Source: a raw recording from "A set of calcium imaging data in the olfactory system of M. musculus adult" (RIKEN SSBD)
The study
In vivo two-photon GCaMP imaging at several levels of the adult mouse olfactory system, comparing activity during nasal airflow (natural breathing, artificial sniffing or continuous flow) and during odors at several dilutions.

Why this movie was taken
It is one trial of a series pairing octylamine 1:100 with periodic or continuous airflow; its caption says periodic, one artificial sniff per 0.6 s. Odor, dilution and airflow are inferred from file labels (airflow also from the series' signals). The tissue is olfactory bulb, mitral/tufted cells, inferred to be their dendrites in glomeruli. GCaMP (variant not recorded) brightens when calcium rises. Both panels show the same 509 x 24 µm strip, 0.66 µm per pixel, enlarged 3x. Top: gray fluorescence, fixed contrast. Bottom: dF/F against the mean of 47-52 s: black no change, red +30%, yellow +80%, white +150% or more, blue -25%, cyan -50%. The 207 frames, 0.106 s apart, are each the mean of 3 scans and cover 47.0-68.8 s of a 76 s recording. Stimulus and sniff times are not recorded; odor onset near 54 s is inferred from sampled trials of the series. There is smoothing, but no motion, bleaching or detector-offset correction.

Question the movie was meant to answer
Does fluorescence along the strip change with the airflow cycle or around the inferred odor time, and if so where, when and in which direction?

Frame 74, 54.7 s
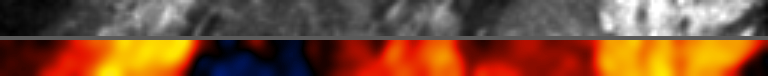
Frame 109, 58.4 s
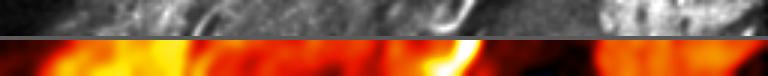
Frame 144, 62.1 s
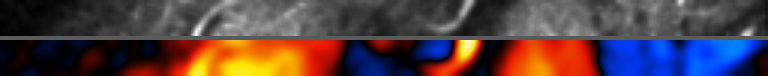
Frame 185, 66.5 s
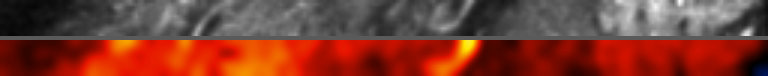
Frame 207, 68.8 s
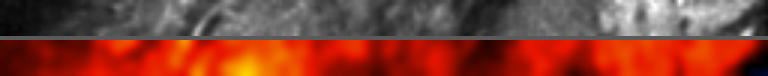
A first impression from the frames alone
A single hooked process is recruited late, does not follow sniffs and outlasts the odor by about 6 s. The process is not distinct before odor or in the first volley. It brightens from 55.3 s, about one sniff after the tissue around it, reaches 150% or more, stays steady while adjacent tufts cycle, remains bright when they fall below baseline at 61.3 s, and fades to background by about 67.5 s. The late start and slow end suggest an integrator or persistent firing state, not passive following of sniff input. Its identity is open: a mitral/tufted dendrite with plateau or saturating calcium, or, if expression is not cell-specific, a juxtaglomerular or glial process. The notes describe its persistence but not the possibility of a different cell type.

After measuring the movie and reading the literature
One nerve-cell branch keeps glowing after odor ends
In 3 of 3 octylamine trials of one strip of mouse olfactory bulb, one thin branch at a glomerulus edge lit up about one sniff later than the tissue beside it and stayed bright 3 to 5 seconds after that tissue fell silent; in the one trial with pulsed air, it then brightened with each pulse, about half a cycle behind its neighbors.

First the limits: there is one process, in one strip, with one odor, in three trials, of which one has pulsed air. No soma, marker, stimulus trace or electrical recording exists, so cell type and mechanism are untested.

A thin curved process at a glomerulus edge, beside a dark gap, is nearly invisible before the odor and becomes one of the brightest structures in the strip during it. Surrounding tissue responds at 54.7 s; the process starts at 55.26 s. When the odor ends, the right tuft is below its pre-odor level by 60.8 s, whereas the process stays above half of plateau until 66.0 s. It is not clipped, in-plane shifts are 0.2 pixel or less, and it repeats in 3 of 3 trials, with half-fall at 64.7 and 63.9 s in the others. The decay has a shoulder in all three.

'Does not follow sniffs' needs correcting. During the odor its modulation is shallow, 3-4%. After the odor, in the one pulsed-air trial, it oscillates at the airflow period with 9-13% depth in 4 of 4 windows, about 155 degrees behind the right tuft (p 0.001 against autocorrelated noise). The rhythm is in unsubtracted pixels and strengthens when leakage is removed. In the two continuous-air trials it is absent in one and marginal in the other (p 0.33 and 0.046, with 4 to 8 times smaller amplitude).

Some measurements narrow this. A weak pre-odor rhythm exists in the process pixels and is explained by leakage only if the fitted coefficient is right. A second curved process also persists, but starts with the first volley and stays nearly in phase. Pixels of the leftmost glomerulus are also late-phase after the odor (94, with none before), so the late phase is not special to this process.

The best reading, inferred, is a dendrite of one mitral or mitral-like cell. Mitral cells elsewhere begin 0.5-2 s after odor onset and can rise and decay slowly, unlike tufted cells (PMC4219419). Prolonged mitral excitation (PMC6597857) and slow glutamate offsets (PMC8059884) are also in print. An integrator or persistent firing is possible but not demonstrated: slow calcium clearance and indicator compression could produce part of the tail and the shallow plateau modulation. A glial origin is unlikely.

Not found in print is the late-phase airflow rhythm that appears after the odor, and it rests on one trial with residual odor not excluded. Repeats with pulsed air, and pulsed air switched on only after the odor, would decide it. The source paper could not be read.

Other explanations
1. Slow calcium clearance, buffering or partial indicator saturation after a strong burst, without persistent firing (about 0.2 as main cause). For: dF/F about 6; depth 3-4% at plateau and 9-13% once dimmer, as compression would give; saturation can also give a shoulder before the fall. Against: modulation with each air pulse. May coexist with the best explanation.
2. Juxtaglomerular interneuron or external tufted process (about 0.15). For: glomerulus-edge position; slow glomerular-interneuron responses exist (PMC4219419). Against: their latencies are mostly < 0.5 s there; expression is inferred to be mitral/tufted.
3. Glial process (< 0.03). Against: rises within about 1 s, pre-odor events of 0.6-0.9 s, 0.6 s modulation.
4. Focus shift or motion (< 0.03). Against: shifts <= 0.2 pixel, neighbors keep their shape, 3/3 trials; pulse-locked motion would give similar fractional depth during the odor, measured 3-4%. Axial motion was not measured.
5. Leakage, flank subtraction, averaging or excerpting (< 0.05). The antiphase rhythm is in the unsubtracted core and strengthens when leakage is removed. Averaging 3 scans to 0.106 s still samples the 0.6 s cycle nearly 6 times, and does not invert phase; it can blur onsets by about 0.1 s. The strip's narrow crop hides where the process goes, and the excerpt ends at 68.8 s.
6. Residual odor after valve closure: could sustain and pulse the hook; not excluded without a stimulus trace, though adjacent tissue falls below baseline.

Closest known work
PMC4219419 (opened; Adam et al. 2014) is nearest. Same: late (0.5-2 s), slow-rise and slow-decay mitral responses; fast, adapting tufted ones. Differs: somata, no sniff-cycle resolution or post-odor late-phase locking in the passages read. Left as new: only the post-odor late-phase airflow modulation, in 1 trial.
PMC6597857 (opened in passages; Short and Wachowiak 2019): prolonged mitral excitation outlasting sensory input, often longer than the 4 s between sniffs. Differs: single-inhalation averages, not a trace through odor end.
PMC8059884 (opened in passages; 2021): glutamate on mitral/tufted dendrites can show prolonged increases returning slowly after odor offset. Differs: glutamate, glomerular signals.
PMC3578271 (opened in passages): juxtaglomerular ON and OFF responses. Differs: OFF cells start at offset; the hook starts during the odor.
PMC3610170 (opened in passages): sniff-driven mitral/tufted variability; no matching single process found.
Post-odor 'afterimage' in bulb output and opposite sniff phases of mitral and tufted cells are recalled from memory; searches (13, 18, 21, 25) did not return those papers.

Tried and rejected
Display clipping in the hook (highest gray value 246). In-plane drift. Real suppression in the first volley (negative ridge comes from flank subtraction; core rises slightly). Visible spread along the hook (lower arm is 0.1-0.2 s earlier in two movies but contaminated by tissue; 54.72 s in Oca_18 is plainly contamination). Pulsed air slows decay (65.96 s against 64.69 and 63.94 s: n = 1 v 2). Pulsed air suppresses spontaneous events (same limit). Late phase unique to the hook (rejected). The frame-shuffle p values of a check are too liberal: control pre-odor windows reach p 0.012 and 0.035, so AR(1) surrogates were used instead.

